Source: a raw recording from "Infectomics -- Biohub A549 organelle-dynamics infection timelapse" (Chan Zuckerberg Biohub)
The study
The archive images live A549 human lung adenocarcinoma cells carrying fluorescent reporters, in 3D over time on a combined label-free and light-sheet microscope, with or without flavivirus. With this marker, 30 fields in five wells received Zika virus at MOI 5 and 6 fields in one well were uninfected controls.

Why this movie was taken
It is one Zika field from that systematic collection, not chosen for what it shows, so it may be uneventful. Left: fluorescence, green = G3BP1 (cytosolic; gathers in stress granules), magenta = pAL17, a viral infection reporter. The record does not explain pAL17; from general knowledge, sensors of this kind are anchored in the endoplasmic reticulum and move into the nucleus once cut by the viral protease. Right: label-free phase of the same field, one plane. There are 55 frames, 30 min apart, from 3 to 30 h after infection (taking the archive's time as the first frame); 0.227 µm per pixel. Fluorescence is a projection that may not span the cells' whole depth, at gamma 0.7 and fixed contrast; the brightest parts can saturate. Bleaching, drift and focus are uncorrected. Fields of one well can overlap.

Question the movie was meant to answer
How, if at all, do G3BP1 distribution, the infection reporter and cell appearance change over time after Zika virus is added, and in which cells?

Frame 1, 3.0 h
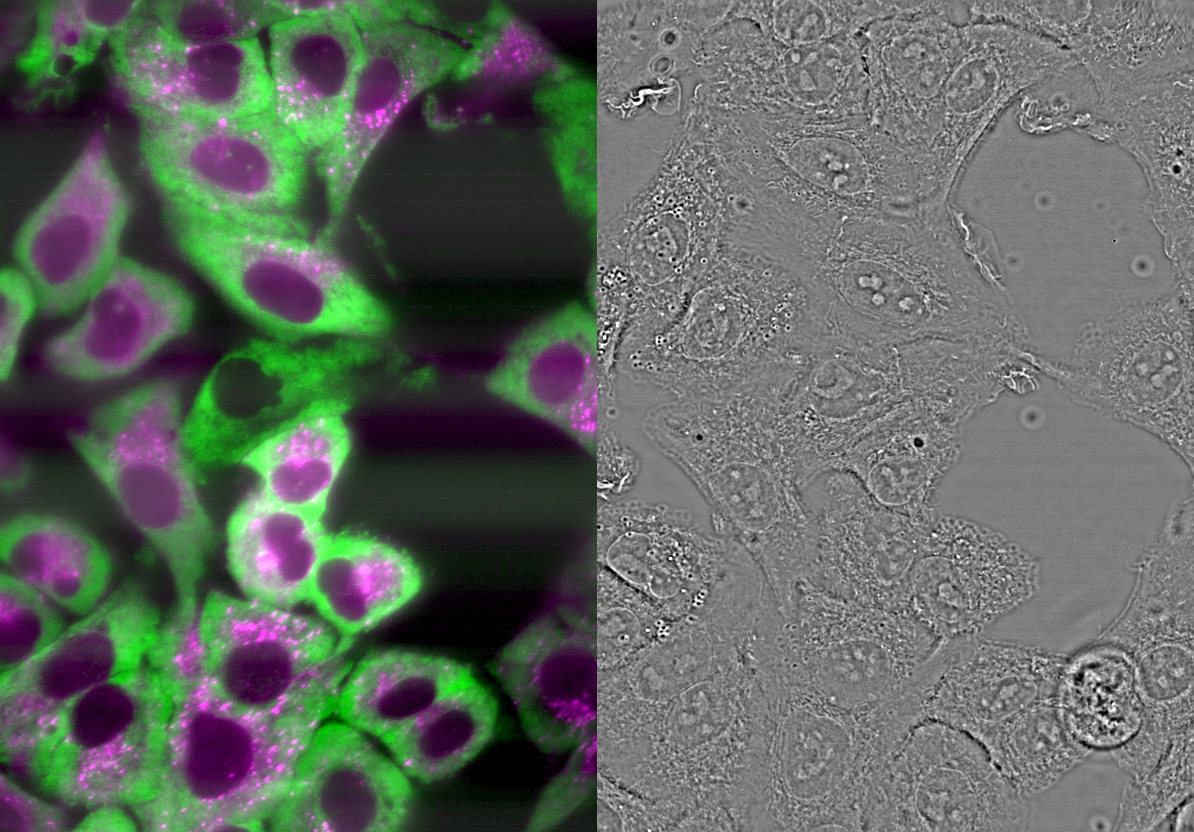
These A549 lung epithelial cells still look unstressed three hours after Zika was added. G3BP1, an RNA-binding protein, fills their cytoplasm smoothly and stays out of the nuclei, with no stress granules visible. In other work, stalled translation, for instance after the kinase PKR senses double-stranded RNA, releases mRNA that G3BP1 condenses into granules; flaviviruses often block this. Zika replicates on remodelled ER membranes, where its NS2B-NS3 protease cuts the viral polyprotein. If pAL17 works as such sensors usually do, the same cut would free it to enter the nucleus, so the movie can ask which cells become infected and whether G3BP1 responds.

pAL17 sits mostly in perinuclear patches and puncta, perhaps ER, Golgi or lysosomal pools, but many nuclei already carry a weaker, even signal. At 3 h little viral protease is expected, so this is probably baseline leakage or out-of-focus light; infection should be judged by a rise within each cell. One cell in the central group has G3BP1 but almost no pAL17, so it could be infected without reporting it.

Phase shows spread cells with clear nucleoli, some loaded with vesicles or droplets, bordering open substrate. One rounded, granular cell could be dying or dividing; a single frame cannot tell.

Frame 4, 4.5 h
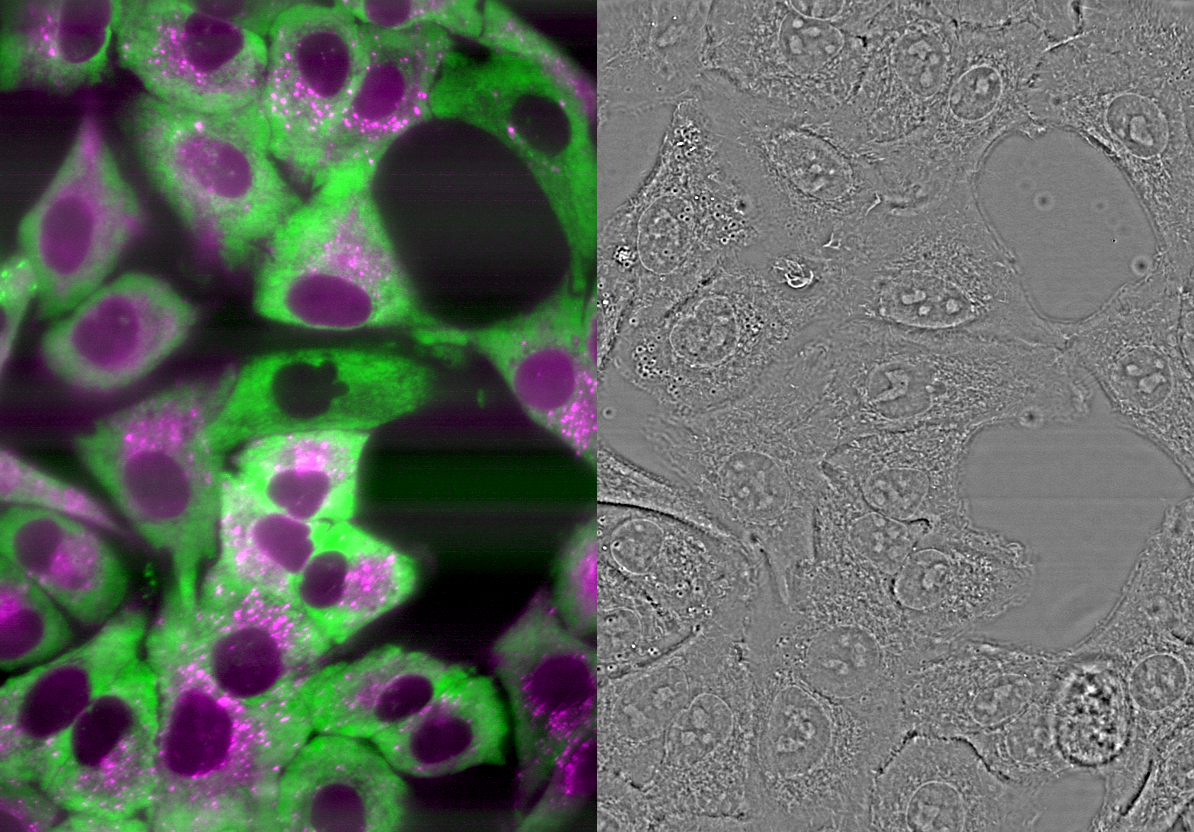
The cells are mainly spreading and rearranging, with no visible response to virus yet. The three clustered cells, more rounded at 3 h, flatten against one another, and the cells around the upper bare patch draw smooth, concave margins around it, probably tensioned by actomyosin. The cell bordering that patch on the centre side shows polarity: its pAL17-rich pool, hugging the patch-facing flank of the nucleus at 3.0 h, spreads outward into the cytoplasm on that side while the nucleus comes to lie at the rear, as when the Golgi and centrosome reorient in migrating cells.

No nucleus gains pAL17. In the clustered cells the nuclear signal even fades as they flatten, supporting out-of-focus light as part of the baseline. G3BP1 stays diffuse; a few bright specks in a cell cut off by the field edge are too little to call stress granules.

The round granular cell has stayed round for 1.5 h without dividing and has little of either reporter at its site, which makes death more likely than mitosis.

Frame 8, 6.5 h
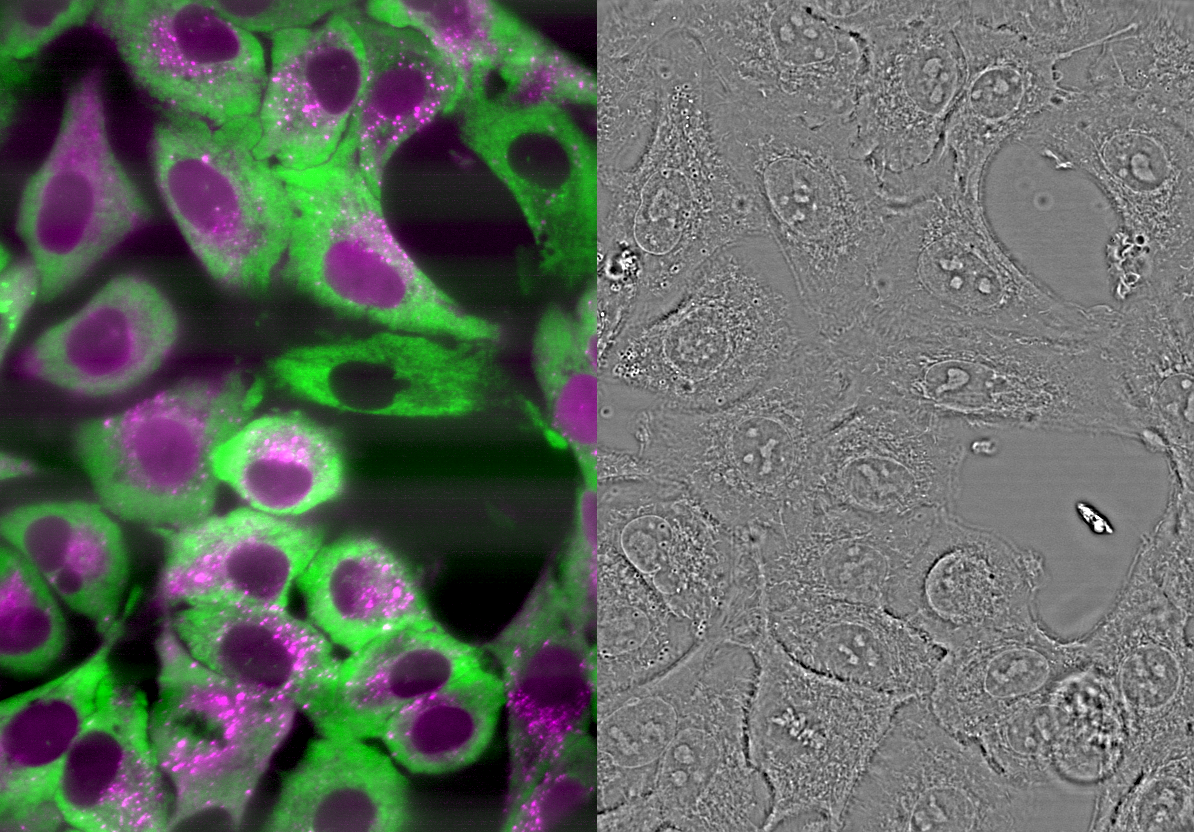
One cell among the crowded cells below the cluster has entered mitosis. Its nucleus was intact at 6.0 h; by 6.5 h the envelope has broken down, phase shows condensed chromosomes in a ragged central group, and pAL17 puncta have scattered around them. This is probably prometaphase, so Zika exposure has not stopped this cell cycling. Mitosis also complicates the readout: mixing and envelope reassembly could change nuclear pAL17 without any viral protease. G3BP1 fills the mitotic cell without obvious granules.

The three clustered cells, which had been flattening together, now pull apart. The cell nearest the pAL17-poor cell separates by 5.5 h, and it and the patch-facing cell round up, probably as contractility overcomes adhesion.

Nuclear pAL17 has begun to rise in some undivided cells. It gains roughly 35 to 50% from 5.0 h in the left-hand neighbour, the cell bordering the upper patch and a cell at the right edge, while the nucleus of an upper cell stays flat, so this is not a field-wide drift. In the left-hand neighbour the perinuclear pool has spread and may overlap the nucleus; in the patch-bordering cell it lies largely outside. Early cleavage is possible but unproven. G3BP1 stays diffuse in the other cells, and the round granular cell still has not divided.

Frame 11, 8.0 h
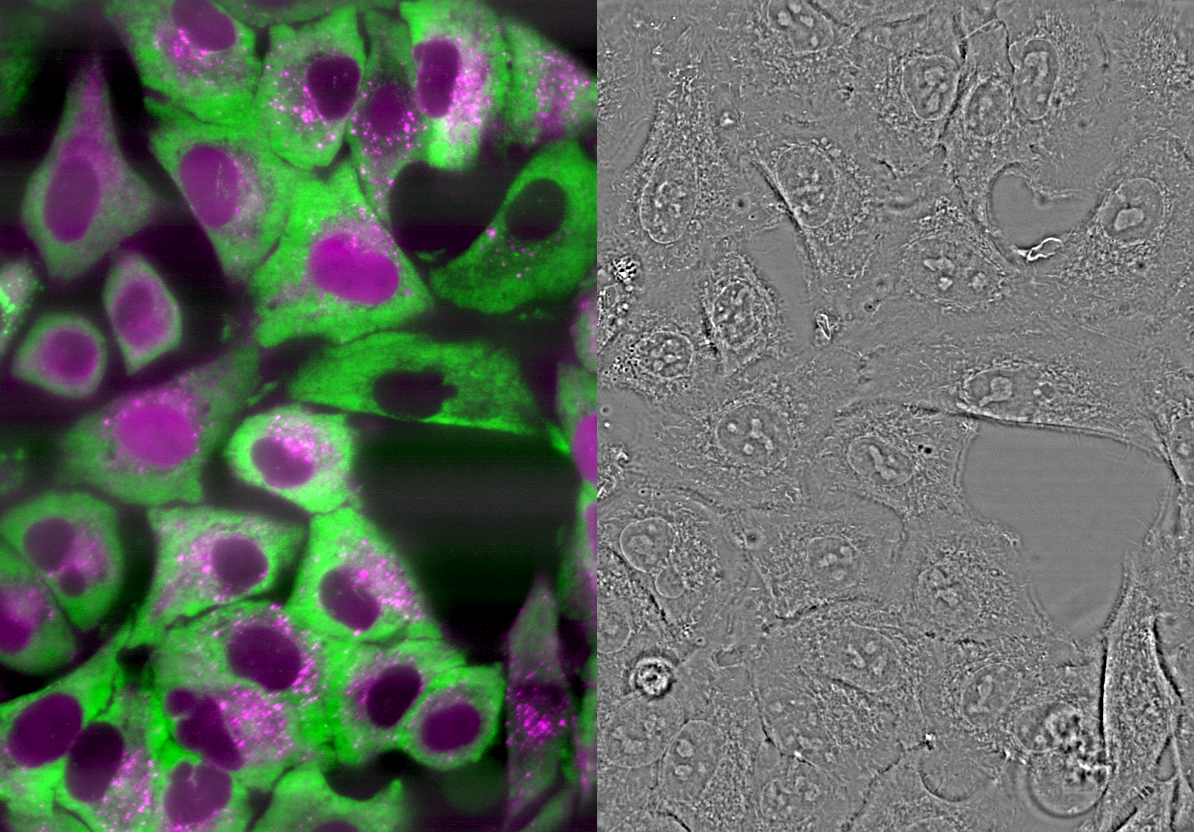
Two cells have divided, and their daughters show that nuclear pAL17 differs between lineages. The prometaphase cell had split by 7.0 h. Its daughters' re-formed nuclei are lobed, one with a small separate rounded body that is perhaps a micronucleus, and stay dim while pAL17 remains in perinuclear puncta. A cell at the left side was rounded with a metaphase plate at 7.0 h, pAL17 spread through its cytoplasm, and was two cells by 7.5 h. Both daughter nuclei quickly regained pAL17, suggesting re-import of a soluble, nuclear-targeted pool. So in some cells the earlier baseline is probably real nuclear reporter rather than out-of-focus light, and it predates this division.

The left-hand neighbour of the cluster and the cell bordering the upper patch have gone on brightening without dividing: the first nucleus now holds about twice its 5.0 h signal, the second about 1.6 times. They are the best candidates so far for protease cleavage, though overlap with the perinuclear pool or flattening remains possible.

G3BP1 stays diffuse, including in both sets of daughters. Neighbours are advancing into the upper patch and shrinking it.

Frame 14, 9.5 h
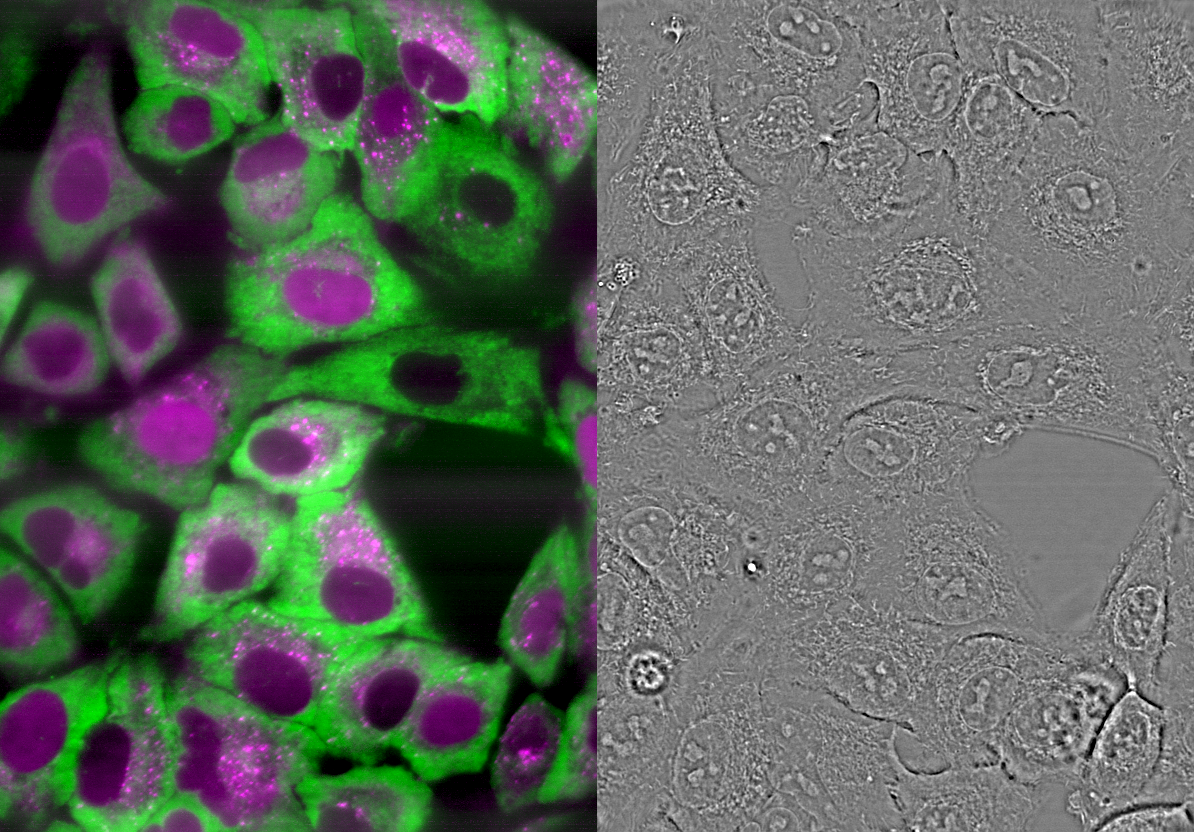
Division continues, and one of these mitoses strengthens the case for a soluble nuclear pool of pAL17. The cell above the patch-bordering cell has an evenly labelled nucleus at 8.0 h. By 8.5 h that signal is dimmer and threaded with brighter strands, probably infolded membrane in late prophase. By 9.0 h the nuclear outline has gone, phase shows condensed chromosomes, and both reporters spread through the cell. By 9.5 h it is two daughters whose nuclei hold pAL17 again while excluding G3BP1. The spindle-shaped cell beside the lower open area also rounds and splits by 9.0 h.

The two candidate nuclei keep their signal but gain only about 8% more from 8.0 h, so their rise has slowed. Most of the surrounding puncta now lie outside them, which weakens the overlap explanation. A crowded lower cell at the left side, also undivided, has begun to brighten its nucleus from a low start, which suggests that cells switch on at different times.

The upper patch has closed as the pAL17-poor cell on its far side flattened across it, thinning its G3BP1 signal. G3BP1 stays diffuse, with no stress granules.

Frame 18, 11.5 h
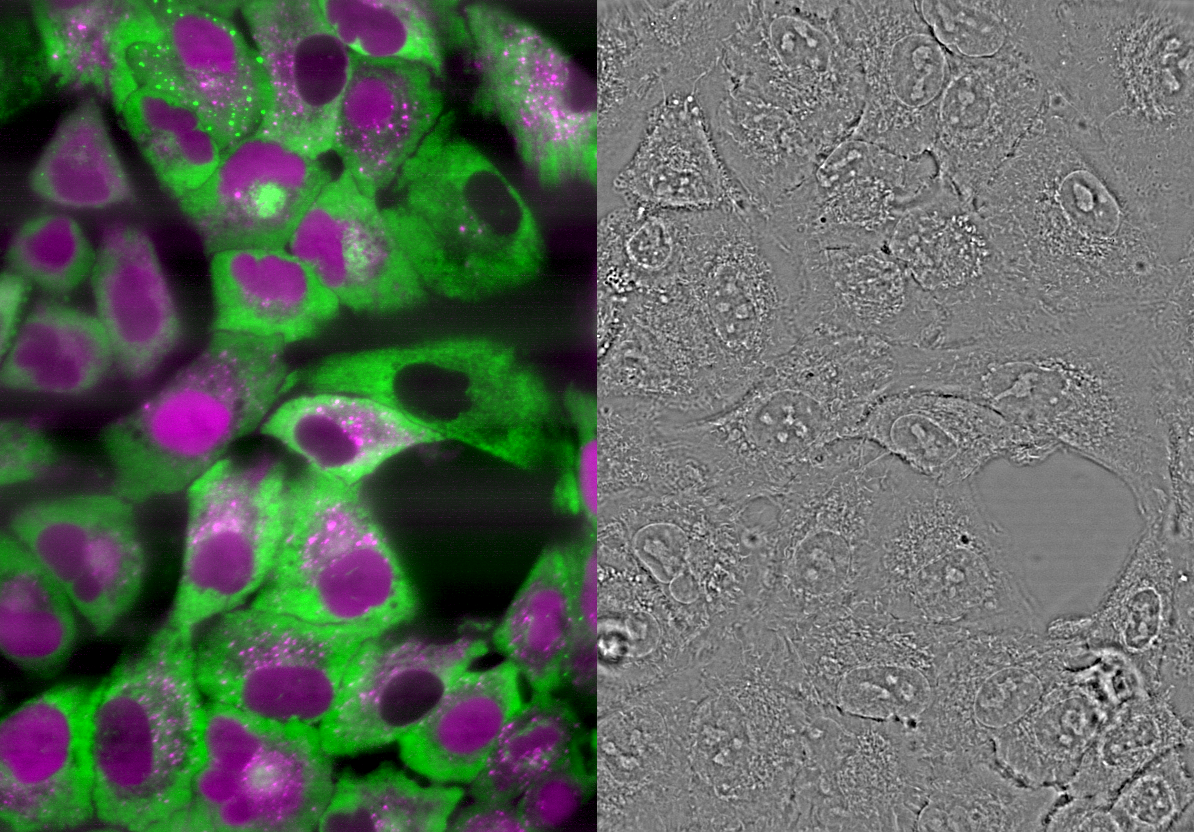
G3BP1 changes behaviour for the first time, in two ways. The patch-bordering candidate cell forms many bright cytoplasmic G3BP1 granules at 10.0 h. They are gone by 10.5 h, when its nuclear boundary has broken down, and it is two daughters by 11.0 h. A cell near the upper edge has scattered granules at 11.5 h, absent at 11.0 h. These could be stress granules or, since A549 cells given double-stranded RNA make small G3BP1 bodies through RNase L instead [PMC7008361], RNase L-dependent bodies; G3BP1 alone cannot separate them. Mitosis dissolves stress granules in other work, but granules can also come and go in infected cells.

In a cell next to the patch-bordering one, probably a daughter of the earlier division, G3BP1 gathers beside the nucleus from 10.0 h, and the patch grows and compacts while the nucleus curves around it. This is probably a Zika replication site: G3BP1 associates with replication complexes [PMC6613768], and remodelled ER forms a compartment that dents the nucleus [PMC8699624]. Similar, fainter patches lie beside one new daughter's nucleus and a lobed nucleus in the crowded lower cells.

Several of these nuclei brighten in pAL17, consistent with cleavage, but post-mitotic re-import confounds the daughters. The undivided left-hand neighbour, also brighter, is cleaner evidence. Another cell at the left side divides by 11.0 h.

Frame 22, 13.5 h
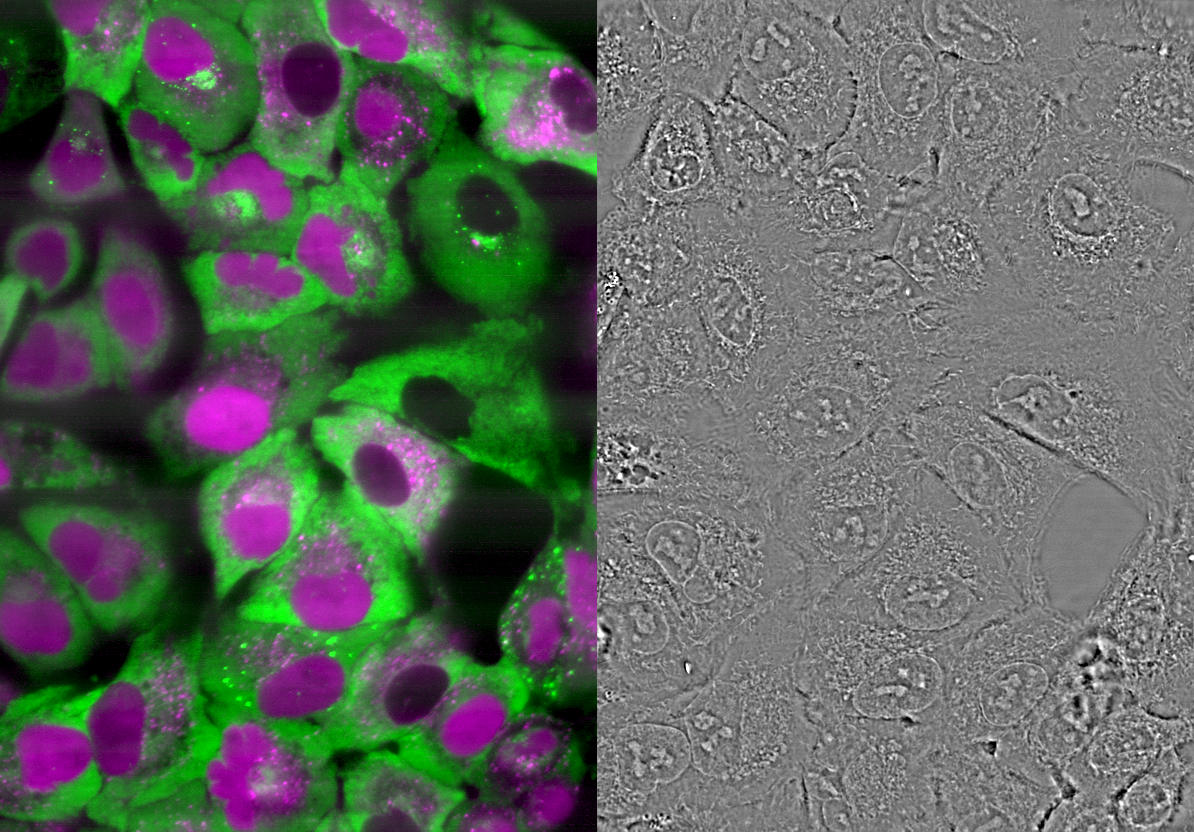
In two cells G3BP1 now passes from scattered granules to a patch against the nucleus. The pAL17-poor cell that closed the upper patch is diffuse at 11.5 h and studded with granules at 12.0 h. By 12.5 h fewer granules remain, mostly around the nucleus, and a small juxtanuclear patch brightens by 13.5 h as the cell's outline smooths and its cytoplasm evens out. The cell near the upper edge follows the same course, so the patch-bordering cell's granules before division were perhaps this stage too. The order is not yet a rule, because the daughter cell with the first patch was not caught with granules before it.

One guess is that exposed viral RNA briefly triggers granules, which then dissolve or move inward as viral RNA captures G3BP1 at replication sites. Granules gathering at the centrosome could look similar.

The pAL17-poor cell's nucleus stays dark, so a cell can probably be infected without reporting it. Conversely, the left-hand neighbour keeps a very bright nucleus but diffuse G3BP1.

By 13.5 h granules appear in a cell below the cluster, and one at the right edge fills with them within half an hour, so onset is asynchronous and abrupt.

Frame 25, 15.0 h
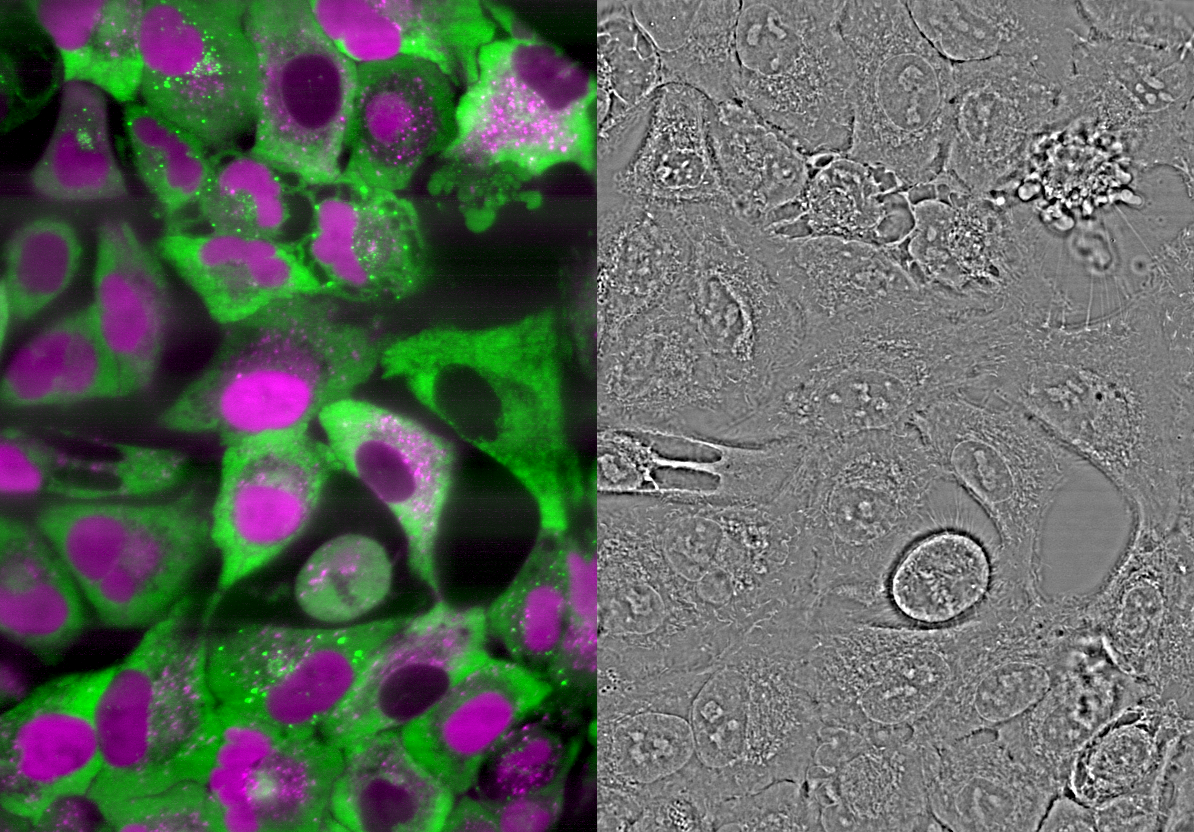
The pAL17-poor cell that closed the upper patch dies. Its juxtanuclear G3BP1 patch grows brighter and smoother through 14.5 h, while its outline stays intact. By 15.0 h it has collapsed into a ball of blebs above retraction fibres, with G3BP1 inside the blebs. This fast, blebbing collapse is probably apoptosis, perhaps virus-induced, and its dark nucleus never signalled infection.

G3BP1 patches can also break up, so the granules-then-patch order I proposed is not fixed. In the upper-edge cell and two of the lobed-nucleus cells below it, compact patches give way to scattered granules. Those two cells also retract into strands with vacuole-like gaps, suggesting worsening stress or failing adhesion. The right-edge cell loses most of its granules, while those below the cluster enlarge.

The lowest clustered cell enters mitosis. Its nucleus loses most pAL17 by 14.5 h while still excluding G3BP1, probably because the envelope leaks smaller proteins first; by 15.0 h it is round with condensed chromosomes.

